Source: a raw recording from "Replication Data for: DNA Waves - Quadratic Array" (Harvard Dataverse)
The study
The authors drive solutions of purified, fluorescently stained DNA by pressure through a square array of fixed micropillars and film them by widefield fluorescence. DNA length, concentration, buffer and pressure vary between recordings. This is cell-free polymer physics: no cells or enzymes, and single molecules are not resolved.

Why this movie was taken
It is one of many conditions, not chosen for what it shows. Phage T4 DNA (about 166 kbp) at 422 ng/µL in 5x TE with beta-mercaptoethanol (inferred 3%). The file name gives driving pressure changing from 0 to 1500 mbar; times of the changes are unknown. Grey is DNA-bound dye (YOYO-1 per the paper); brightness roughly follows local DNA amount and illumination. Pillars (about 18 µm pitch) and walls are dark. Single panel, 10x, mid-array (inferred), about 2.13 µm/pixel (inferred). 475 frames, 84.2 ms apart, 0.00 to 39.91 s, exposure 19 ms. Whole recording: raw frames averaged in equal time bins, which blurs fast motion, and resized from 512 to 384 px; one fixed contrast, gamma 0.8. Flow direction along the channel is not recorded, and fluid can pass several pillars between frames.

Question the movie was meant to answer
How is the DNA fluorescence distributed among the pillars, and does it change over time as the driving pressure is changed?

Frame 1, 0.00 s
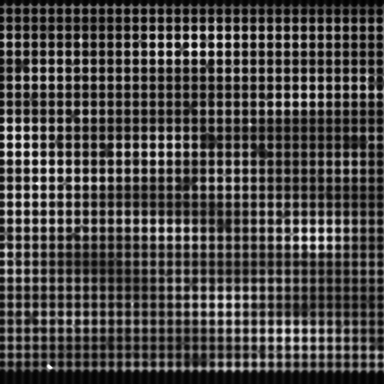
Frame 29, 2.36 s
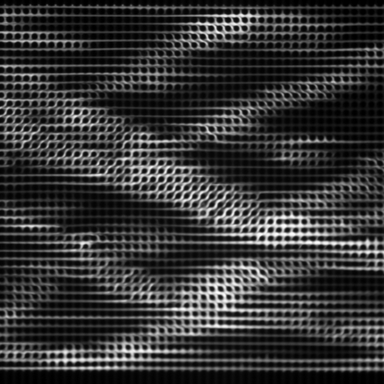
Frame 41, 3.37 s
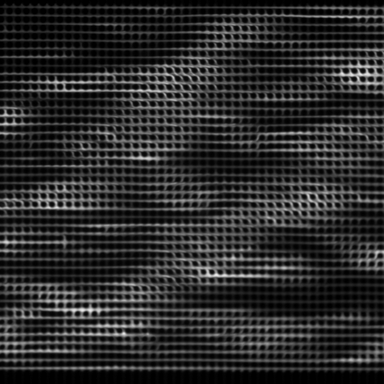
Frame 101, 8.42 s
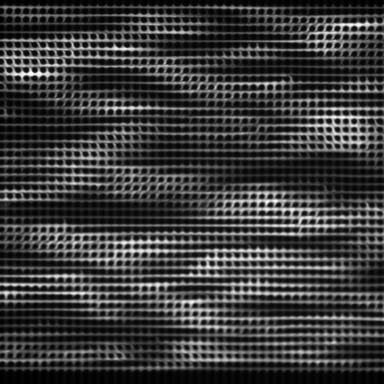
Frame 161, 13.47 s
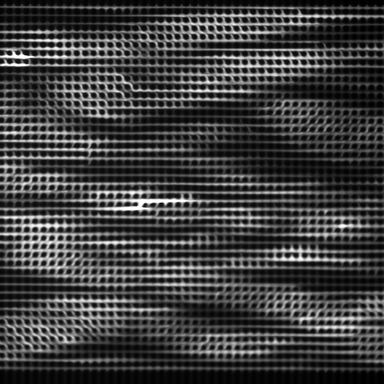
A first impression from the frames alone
Cross-gaps lose their DNA signal within about 0.2 s, before bands appear, implying DNA separates from solvent. Seen: gaps bright at rest are mostly dark by 2.19 s, while lanes carry continuous threads and coherent bands come later. Established: the liquid is nearly incompressible, so a gap cannot simply empty. Solution containing less DNA must replace what leaves. Inference: the entangled network is probably pulled out as a connected strand while solvent back-fills, a very local stress-driven demixing that may be the primary instability, with bands as its secondary organisation. Alternatives are lower dye emission from stretched chains, or DNA moved out of the focal depth.

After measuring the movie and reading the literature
Gaps behind pillars lose DNA when flow starts
When flow starts from rest, about 86% of the sheltered spaces between successive pillars lose more than half their DNA glow within about two frames, and the first bright diagonal bands show up in that same frame; the same laboratory had already reported that such spaces become DNA-poor.

The main test this idea needs, a marker for solvent volume, cannot be run on these files, and the claimed order came out unresolved: bands already exist in the first frame with dark gaps, in 2 of 2 starts from rest. DNA loss is seen; separation from solvent is inferred.

At rest the image is static for 25 frames. When pressure arrives, the lanes move first: their fine pattern blurs in frame 26 while the pattern in the sheltered gaps survives (r = 0.98). One 84 ms bin later, 1383 of 1596 gaps (87%) are below half their rest signal, with a median of 0.21. The 2000 mbar movie gives 1357 of 1596 (85%). Restarts from slowly flowing solution are weaker: 47% and 60%, with bands already extensive. At 21 ms per frame, 1756 of 1763 gaps empty at least once during sustained flow, and binning those raw frames slightly lowers, rather than creates, the share of dark gaps. Averaging therefore did not produce the depletion, but it limits the timing, and the third file is an excerpt without a start.

Most later band area was emptied first: 73% and 64% of gaps bright two frames later had been nearly empty. Roughly half of the emptied gaps lay at least four pitches from any bright gap (608 of 1301 and 706 of 1222). So emptying does not need a neighbouring band, though the first bands may arise with it.

Does DNA part from solvent? Partly supported. Stirring cannot make fluid poorer than what was there. Allowing a 30% loss from dye alignment (my estimate), 82% of gaps in each movie fall below the 1st percentile of rest gaps. Against this, the lost signal does not reappear in the throats (+11% and +7%), the field total falls 23%, throats later fade to 0.77, and gaps and throats brighten together at 1761 of 1763 sites. Uncalibrated emission, or DNA-poor fluid from upstream, could contribute. A connected strand is not shown.

The depletion is known. The nearest paper I opened, PMC10893274, reports low-DNA gaps between pillars along the flow and says stagnation zones there precede all other effects; PMC10603618 puts depleted dead zones first as velocity rises. The source paper could not be read. What remains is start-up timing, gap counts and an inferred separation, for T4 DNA at one concentration.

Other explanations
(1) Lower emission from aligned dye. For: field total down 23% at frame 27 and not recovered in throats; near-uniform dimming at frame 26. Against as sole cause: full alignment should cost about 30% (my calculation for dipoles across the DNA axis, inference), gaps lose about 75-80%, and 1121/1596 throats brighten. Emission was not calibrated. Contributes probably; 0.1 as main cause.
(2) Out of focus. The group's quadratic device is 10.9 um deep, viewed at 10x; a depth shift would itself need separation. Depth was not imaged. 0.05.
(3) DNA-poor fluid already present or made upstream. For: dark clumps at rest move at start; fluid speed unknown. Against: 82% of gaps are poorer than the 1st percentile of rest gaps, and throats stay bright in that bin. 0.15.
(4) Processing. Bleaching, drift, saturation, gamma: rejected. Averaging: rejected for depletion, not for timing. 0.02.
(5) Bands first, or bands and emptying together. Open within one bin; 608 and 706 emptied gaps lie at least 4 pitches from any bright gap. Bands first 0.1; simultaneous 0.3.

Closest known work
NEAREST: PMC10893274 (opened; passages read). Same group, quadratic array. Same: low-DNA dark regions in gaps along the flow; accumulation and shedding of DNA there; stagnation zones in gaps 'precede all other effects'. Differs: ordered by flow velocity, not timed at a start; no demixing argument. LEFT AS NEW: per-gap counts and sub-0.2 s timing at a start from rest, refilling of emptied gaps by later bands, and the concentration argument for separation, subject to the unread source paper.
PMC10603618 (opened; passages read): triangular pillars, lambda DNA; depleted dead zones, then vortices, then waves with DNA accumulating in vortices. Same sequence; different shape and DNA.
PMC6473764 (opened; passages read): two-fluid contraction simulation with stress-induced migration. Same proposed cause, but its recirculation becomes polymer-RICH, opposite to the gaps.
PMC5430809 (listing only): elastic turbulence of entangled DNA in a rheometer; no pillars.

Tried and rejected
Bleaching, saturation, drift: rejected. Haze: pillar centres 18 against 113 in gaps at frame 27, and subtracted. Display gamma: rejected. Averaging as the source of dark gaps: in consecutive raw frames 25.3% of gap samples are below 0.1 and after 4-frame binning 23.3%. Rest brightness as predictor of first bands: r = -0.10 and 0.07; the gap ratio one frame earlier does predict weakly (0.40 and 0.32). Field total as DNA mass balance: dropped, since it falls to about half under flow and reaches 1.23 in the other movie's slow phase. An earlier wording, that lanes 'hold or rise' in three starts, was withdrawn: throats fall at all restart peaks (0.99 and 0.87 of pre-start) and by frame 29. Searches for stress-driven demixing of DNA at pillars or cavities gave nothing closer.

